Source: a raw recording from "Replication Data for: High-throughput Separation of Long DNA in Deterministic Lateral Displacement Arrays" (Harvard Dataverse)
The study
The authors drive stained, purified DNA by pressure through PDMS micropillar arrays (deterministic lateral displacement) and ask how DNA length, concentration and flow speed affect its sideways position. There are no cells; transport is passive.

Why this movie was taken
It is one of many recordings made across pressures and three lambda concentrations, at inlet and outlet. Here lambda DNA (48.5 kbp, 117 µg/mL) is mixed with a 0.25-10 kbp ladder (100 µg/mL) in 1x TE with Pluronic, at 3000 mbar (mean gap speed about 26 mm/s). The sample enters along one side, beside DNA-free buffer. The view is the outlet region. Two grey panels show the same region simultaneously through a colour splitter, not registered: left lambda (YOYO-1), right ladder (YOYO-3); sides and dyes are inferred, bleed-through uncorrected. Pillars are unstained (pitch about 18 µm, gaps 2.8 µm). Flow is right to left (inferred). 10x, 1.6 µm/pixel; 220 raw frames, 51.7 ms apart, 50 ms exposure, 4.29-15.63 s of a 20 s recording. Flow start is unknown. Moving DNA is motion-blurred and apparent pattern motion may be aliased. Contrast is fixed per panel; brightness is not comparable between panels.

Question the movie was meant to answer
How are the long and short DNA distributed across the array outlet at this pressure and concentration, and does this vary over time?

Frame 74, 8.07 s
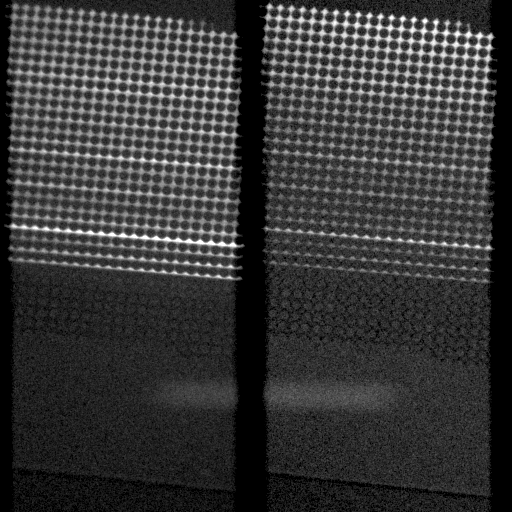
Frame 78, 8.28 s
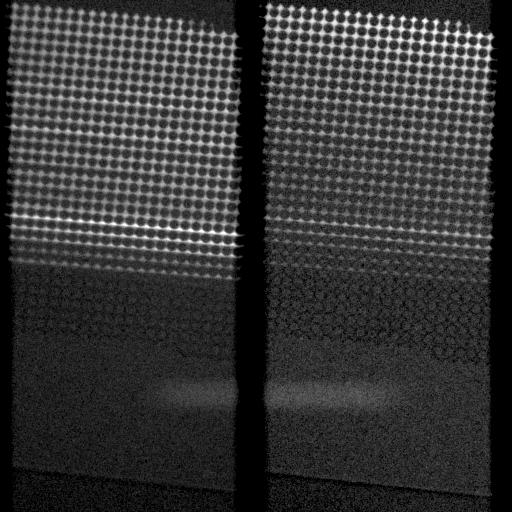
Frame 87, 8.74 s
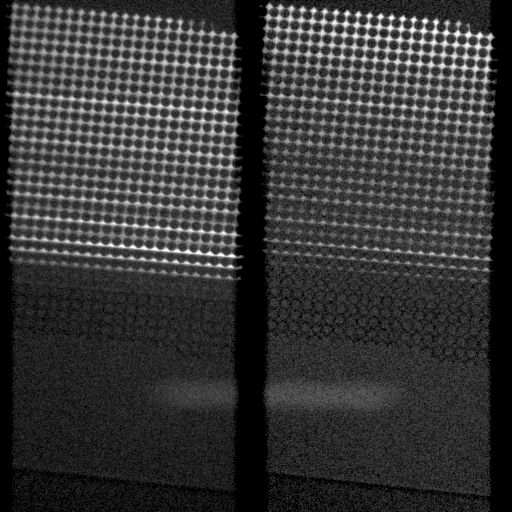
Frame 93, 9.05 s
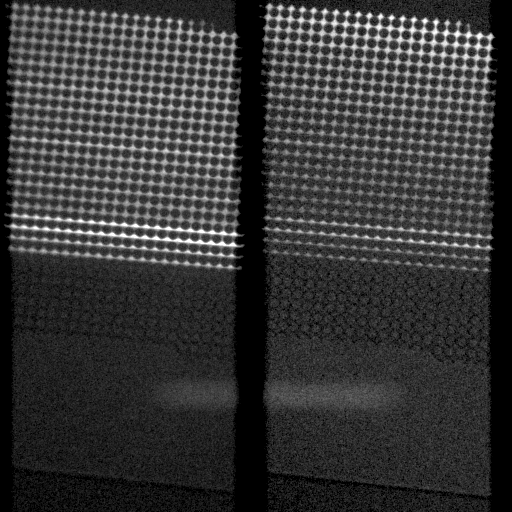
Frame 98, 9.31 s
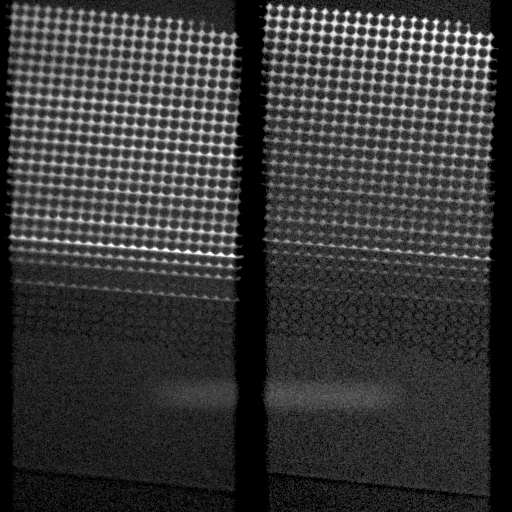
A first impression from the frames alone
Streaks in the buffer lack the ladder-panel copy that a comparably faint far lane has. Frames: the thin streak at 6.88 s and the one ending at 14.65 s have no clear ladder-panel counterpart, whereas the faint far lane at 9.31 s does. Ordinary bleed-through should copy any YOYO-1 source in proportion, so this is a useful internal control. Inference: either the streaks have another spectrum (debris, aggregate), or the lanes carry genuine YOYO-3, through dye exchange or ladder DNA transported with lambda. The latter would change the reading of the separation. Noise could still hide a weak copy.

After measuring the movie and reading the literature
Stray streaks barely show in the ladder channel
Two bright objects crossing the DNA-free buffer appear almost only in the long-DNA colour, while edge lanes of similar brightness carry about nine times more of the short-DNA colour; if the objects carry the same dye, colour leakage is a minor part of the lane signal, but that condition is untested.

When long lambda DNA and a short ladder are pumped together at high concentration, the two colours move together. Since the colours are split without leakage correction, is the ladder colour in the lambda lanes ladder at all? The deciding test, one dye alone through the same splitter, is not available in the movies I had, and the dye on the streaks is unknown. What follows is conditional on that.

What is seen: a full scan of the buffer in the main movie finds two objects, at frames 51 and 200-201. Both have ladder/lambda-panel ratios far below the far lane: 0.072±0.029, then 0.028±0.018 and 0.089±0.038, combined 0.047±0.014. The lane lies between 0.33 and 0.56 in all 25 frames brighter than 8 units, and averages 0.42 even at 3-8 units, though a few dim frames fall to 0.15-0.28. Noise never reached two thirds of a lane-like copy in 217 control frames, and unconverted grey values give the same contrast.

Elsewhere support is thinner. One object at 2000 mbar shows at most 0.09 against 0.27-0.40 in the outer lanes. Three objects in the dilute movie have weak copies but no lane to compare. Because lambda is not displaced there, such objects need not belong to the lambda stream; I read them as aggregates or debris, unproven.

At 100 mbar, 15 far-edge tracks average 0.126, none above 0.3, with more scatter than noise, while brightness-matched spots nearer the sample side reach 0.479. This bounds leakage in that movie, but ladder lies on that side anyway, so it does not prove carriage. At 10 mbar the contrast is absent: 0.18-0.30 across the array, and 0.21 in six edge tracks. Scaling movies by the static bar gives inconsistent leak estimates, from a tenth to two fifths of the main lane value.

My reading is that most of the far lane's ladder-panel signal at 3000 mbar is real second colour (about 0.65), most simply ladder carried with lambda (about 0.5). Green-only debris with ordinary leakage, and dye exchange, each remain possible at about 0.2; YOYO equilibrates slowly, but the mixing time is unknown. Entanglement and bodily movement of the mixed fluid were not separated.

The authors already suggest that lambda may carry shorter fragments. What is left as new is a small within-recording check. Lambda alone, ladder alone and a dye swap would decide it.

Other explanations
1. Lanes are pure YOYO-1 bleed-through and the streaks a greener material (debris): about 0.2. Explains the main movie, including the brightness-independent lane ratio. Against: within the 2000 mbar movie lanes run 0.68 to 0.27, though ladder overlap can raise the inner ones; the 100 mbar far-edge value is near 0.12, if panel gains are similar.
2. Dye exchange putting YOYO-3 on lambda: about 0.2. For: constant far-lane R/L; the 10 mbar movie's similar ratio at all positions fits it or plain leakage. Against: 100 mbar far-edge DNA is low, 0 of 15 tracks above 0.3; YOYO equilibrates very slowly, faster with heat and salt. Time mixed is not known.
3. Sideways excursions of the mixed fluid (viscoelastic instability) instead of entanglement: untested; not separable from (b).
4. Noise, registration or display curve hiding a lane-like copy: below 0.02. Raw grey values give 0.086, 0.034, 0.088 against a lane median of 0.48.
5. Uneven illumination: about 0.03 for the main contrast (rows 24-34 px apart). The 10 mbar ratio is 0.23-0.30 over u=200-350 but 0.18 at 150-200, so it is not flat everywhere.
6. Reflection or camera artefact: below 0.05; streaks follow the lane slope and advance between frames.

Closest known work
PMC9611613 (opened): nearest; same dataset, proposes that lambda carries ladder fragments. Left as new: a within-recording colour comparison, 2 objects against 25 lane frames, and the far-edge ratios at 100 and 10 mbar.
PMC3799460, Nyberg 2013 (opened, passages): YOYO-1 staining is heterogeneous and equilibrates very slowly, faster with heat and salt. Bears on dye exchange; no YOYO-1/YOYO-3 mixture, no pillar array.
PMC10893274 and PMC10603618 (search results only, not opened): DNA waves in pillar arrays at high concentration; two-colour content unknown to me.
PMC4557362 (not opened): tension-dependent intercalator kinetics; a lead only.

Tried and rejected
Bar normalisation across movies (R/L of bar 1.16, 1.07, 0.35, 1.43, 5.9): does not yield one leak constant, so not used to prove anything; its result counts against me and is given above. My earlier statement that the 10 mbar movie is flat and excludes uneven illumination is withdrawn for u below 200 (0.18). The earlier use of two 100 mbar objects (0.088±0.016, 0.141±0.018) is replaced by all 15 usable tracks; the spread exceeds noise, so they are not one uniform class. The automatic tracker rejected most 10 mbar tracks (6 of 100 usable), so that count is weak. True intensity of clipped streaks not recovered: upper limits only. Streak offset from the lane phase not used. PROCESSING: averaging along the lane could dilute a patchy copy but not remove its mean; the decoder's 0.5 px smoothing, fixed contrast and gamma do not make the contrast (raw grey repeat). The excerpt (220 frames of a 20 s recording) limits the number of objects, not their ratio.

